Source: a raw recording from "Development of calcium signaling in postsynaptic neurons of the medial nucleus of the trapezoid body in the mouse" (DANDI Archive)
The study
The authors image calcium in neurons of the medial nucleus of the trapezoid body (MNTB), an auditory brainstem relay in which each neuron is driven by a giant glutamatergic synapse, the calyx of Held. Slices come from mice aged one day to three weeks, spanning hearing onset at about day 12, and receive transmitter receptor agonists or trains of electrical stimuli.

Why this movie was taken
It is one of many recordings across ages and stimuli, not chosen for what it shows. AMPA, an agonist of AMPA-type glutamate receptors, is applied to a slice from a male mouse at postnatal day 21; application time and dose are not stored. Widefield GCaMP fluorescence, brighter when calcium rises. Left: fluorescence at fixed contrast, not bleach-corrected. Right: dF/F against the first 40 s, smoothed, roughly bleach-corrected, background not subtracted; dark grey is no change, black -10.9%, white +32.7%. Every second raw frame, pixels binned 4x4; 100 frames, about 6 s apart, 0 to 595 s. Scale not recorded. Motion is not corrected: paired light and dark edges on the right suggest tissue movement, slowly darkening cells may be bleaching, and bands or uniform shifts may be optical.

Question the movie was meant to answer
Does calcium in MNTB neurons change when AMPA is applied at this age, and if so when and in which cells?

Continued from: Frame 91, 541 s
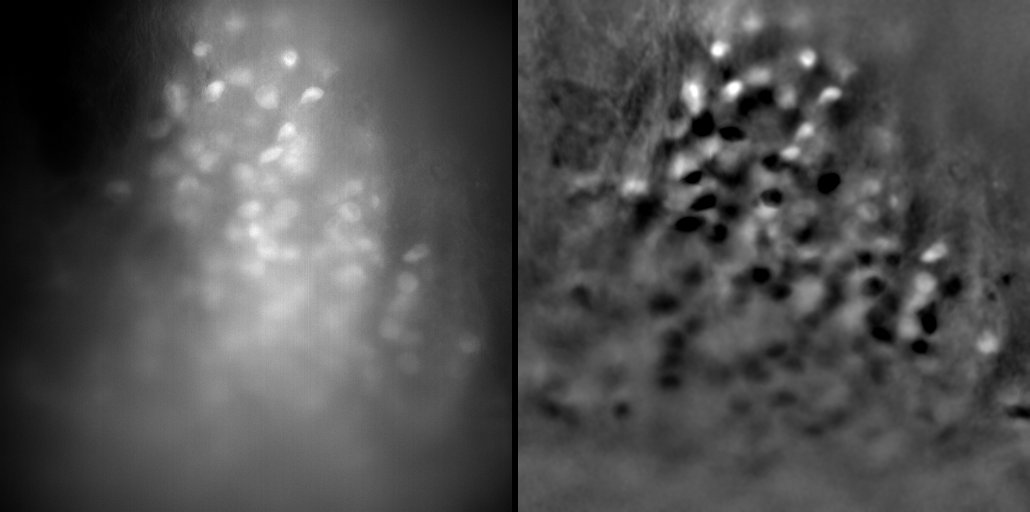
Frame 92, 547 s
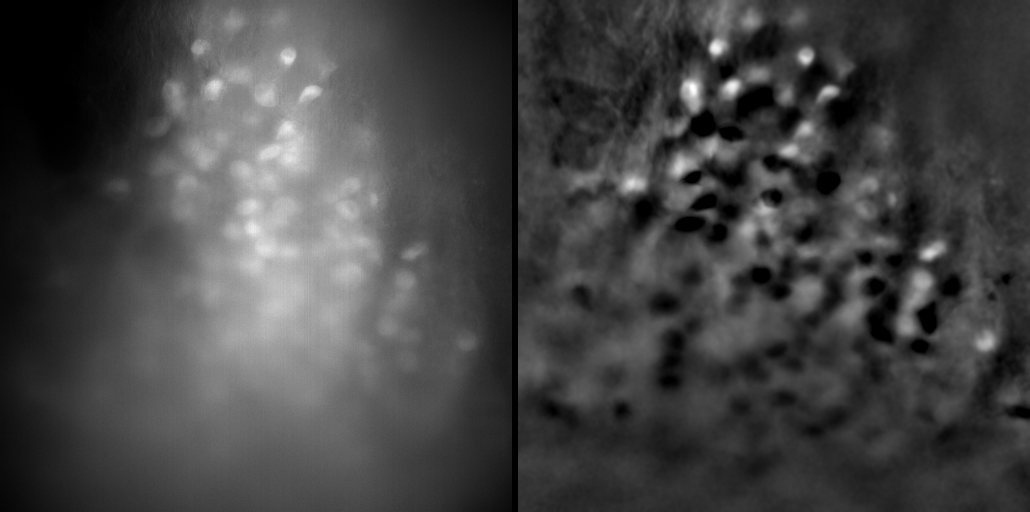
The MNTB neurons show no new calcium change of their own. The broad glow over the deep, blurred part of the nucleus is gone by 547 s, replaced by a dimming that also covers the streaked tissue and the cell-free margin. Pumps and exchangers could clear a brief calcium rise within 6 s, but only from cells that had taken calcium up, so a fall shared with cell-free tissue is probably optical. This quick reversal strengthens the case that the lightening at 541 s was not calcium entry into deep neurons: the single-cell rises seen in this slice took many seconds to build and mostly far longer to fade.

The slice also makes another small step: somata at both ends of the nucleus shift together by a fraction of a cell width, while the dark places they vacated stay put. Some upper somata gain slightly crisper outlines, perhaps from a small focus change. None clearly brightens against its surroundings in this interval, and the mid-nucleus soma that rose until 535 s keeps its level.

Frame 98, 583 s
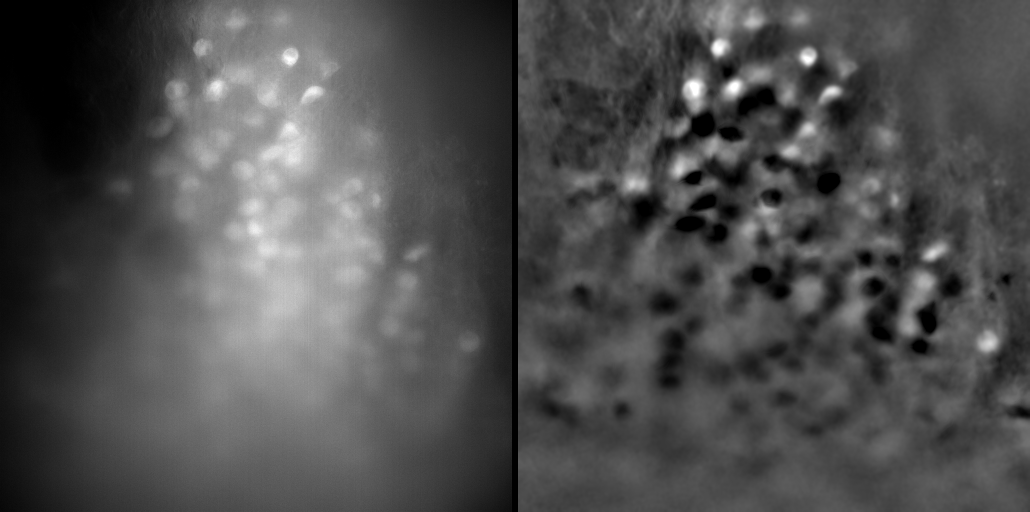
The MNTB neurons show no new calcium rise that can be separated from movement. The slice shuttles back and forth: it steps toward the streaked tissue by 553 s, returns by 559 s, drifts again and steps back at 577 s, each time by a fraction of a cell width at both ends of the nucleus, and is nearly still at 583 s. Upper somata brighten and dim in about equal numbers as this happens, which refocusing does and shared calcium entry would not. The soma in the middle of the nucleus that had risen by 535 s keeps most of its gain.

Several upper somata are more crisply outlined at 583 s, and a few look like rings with a dimmer centre. This fits GCaMP in the cytoplasm and partly excluded from the nucleus, brought into sharper focus by the small shifts. In acute cortical slices, neurons filled with GCaMP right through the nucleus carry a heavy calcium load and do not join evoked activity [PMC11232372]. The ring-like cells are probably not in that state, but most somata are too blurred to judge.

Poor health in some neurons therefore remains one reason why most never responded. Others are weak delivery of AMPA at depth, receptor desensitization, or strong potassium currents that keep the calcium load small.

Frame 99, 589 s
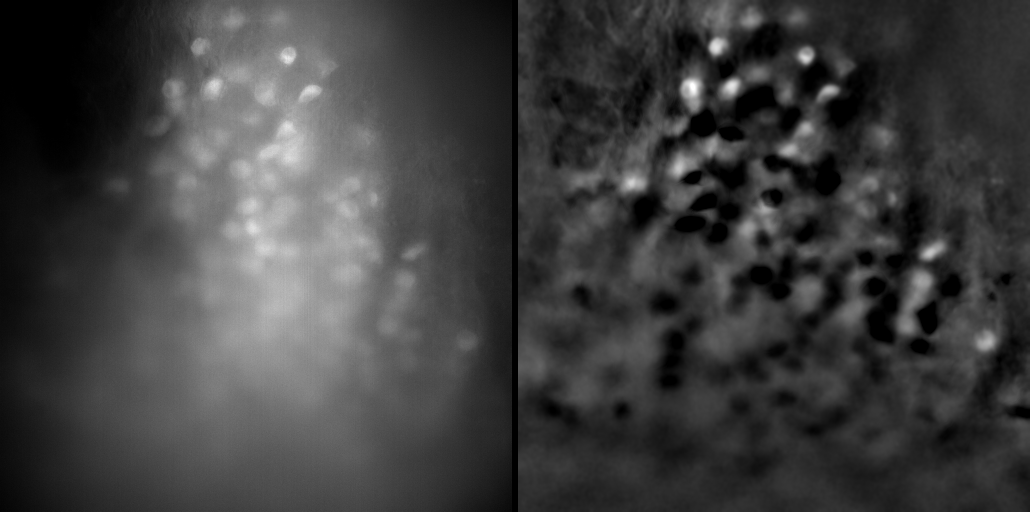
The MNTB neurons show no calcium change of their own as the recording nears its end. All of them dim together between 583 and 589 s, but so do the streaked tissue and the cell-free margin, so the fall is probably optical rather than pumps and exchangers clearing calcium. The dark patches look larger mainly because this dimming adds to the signal already lost where bright cells moved away or left focus. The somata also shift together by a small fraction of a cell width and keep their brightness relative to one another.

Across nearly ten minutes the calcium signals were therefore of two kinds. A modest rise began together in several somata at 144 s, which is probably the response to AMPA. From about 180 s other cells rose singly, slowly and at different times. Neither amounted to a large, lasting elevation across the nucleus, as expected if mature MNTB neurons limit the load through desensitizing receptors, strong potassium currents or effective clearance, though the frames cannot tell which.

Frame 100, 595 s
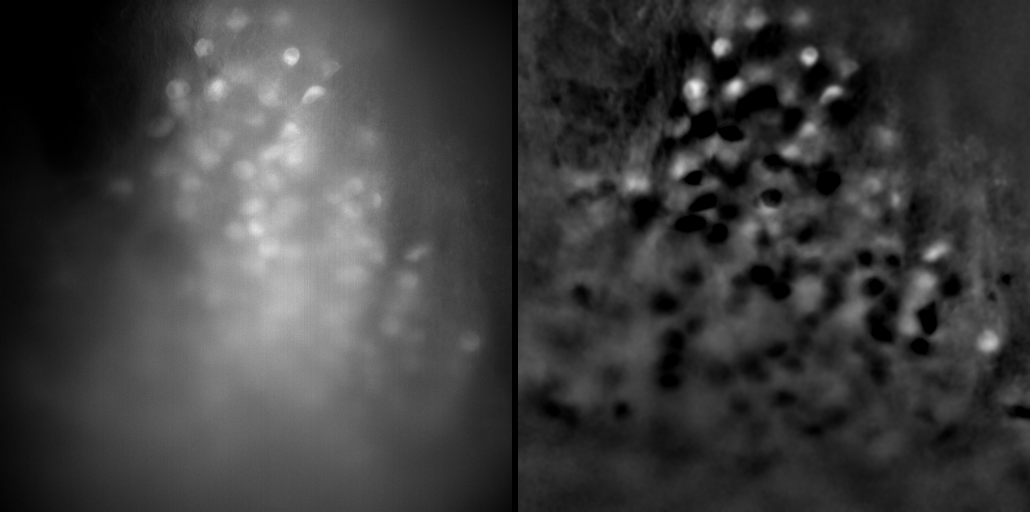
The MNTB neurons end the recording without a further calcium change. Between 589 and 595 s somata at both ends of the nucleus shift together by a small fraction of a cell width, back away from the streaked tissue, and the dark places they vacated stay put. The isolated soma at the far end and the bright upper somata keep about the same brightness against their neighbours, so the slice is shuttling rather than its cells admitting or clearing calcium.

For the question asked, cells and a time can be named. Several somata in the upper group, the middle of the nucleus and the blurred tissue beside it brightened together at 144 to 156 s, and others followed singly up to about 535 s. Most somata showed no separable rise. Glow from out-of-focus tissue is not subtracted, so it dilutes dF/F, and the 1 to 6% changes seen here are smaller than the real ones. Weak calcium entry at P21, rapid receptor desensitization, poor cell health or uneven delivery of AMPA could all explain the silent majority. That AMPA caused the joint rise is probable from its timing, but it would need a vehicle and a receptor blocker to prove.

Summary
MNTB principal neurons normally receive glutamate from one calyx of Held each, which depolarizes them through AMPA receptors. Bath AMPA bypasses the calyx, so calcium could enter through the receptors themselves or through voltage-gated channels, while pumps, exchangers and buffers oppose the rise.

Apart from one brief transient in a single soma at 18 s, the neurons looked near baseline until 138 s. At 144 s several somata brightened together as whole cells, by 1 to 5% of the local light, and peaked by about 156 to 170 s; one was back by 174 s, others stayed up. The whole field lightened with them and had lost that gain by about 204 s. From 180 s other somata rose one at a time, over 20 to 30 s each: two at 180 to 198 s, two at 222 to 252 s, one at 313 to 331 s, one at 355 to 379 s, several at 397 to 463 s, then single cells until about 535 s. Throughout, the slice drifted by about one soma width in all, gliding and springing back, and the focal plane moved, so most light and dark rims in dF/F are displacement. Flicker in the outer bands of the image, such as at 541 to 547 s, was optical.

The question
Calcium did rise, modestly and in a minority of visible cells. The first rise, at 144 s, was in a narrow soma beside the oval edge cell, one in the middle of the nucleus, one at the top of the upper group, a blurred one toward the streaked tissue and a few others. These brightened against their own surroundings while neighbours did not, so refocusing is an unlikely cause. Four other AMPA recordings, at P7, P14 and P21, also brighten from about 144 to 168 s, so the drug was probably applied shortly before that; this makes AMPA the likely cause, but a solution change is not excluded. The later staggered rises are real changes in single cells, including the isolated soma beside the streaked tissue at 409 to 433 s, yet their link to AMPA is uncertain. A large, lasting rise across the nucleus did not occur. Undiluted sizes cannot be given, because out-of-focus glow is not subtracted.

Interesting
1. Single neurons kept raising calcium minutes after the joint onset, each slowly and at its own time. Late arrival of drug at depth, delayed loss of calcium control, or spontaneous activity could cause it. Confidence that they are calcium rises is high for the isolated ones; that AMPA caused them, low. Vehicle, AMPA, and AMPA plus NBQX, with focus held, would test this.

2. The field-wide lightening at 144 to 180 s reached fibres and the cell-free margin. It may be calcium in neuropil and unfocused cells, or an optical effect of the new solution. Confidence in calcium is moderate. Confocal imaging and a calcium-insensitive co-expressed marker would separate these.

3. The slice moved and new somata came into focus, and the ends of the nucleus separated by roughly 2% along one axis. Swelling could contribute, but the spreading began before 144 s, so AMPA is unlikely to have started it, and tilt with refocusing could mimic it. Confidence that it moved is high; that it swelled, low. Z-stacks during drug-free perfusion would test this.

4. Some late somata have rims brighter than their centres, while others look filled. In other slices GCaMP-filled neurons are injured and unresponsive [PMC11232372], so cell health may help decide who responds. Confidence is low, because focus alone can do this. A dead-cell dye, and ionomycin with high calcium at the end, would show whether silent cells can still report a rise.

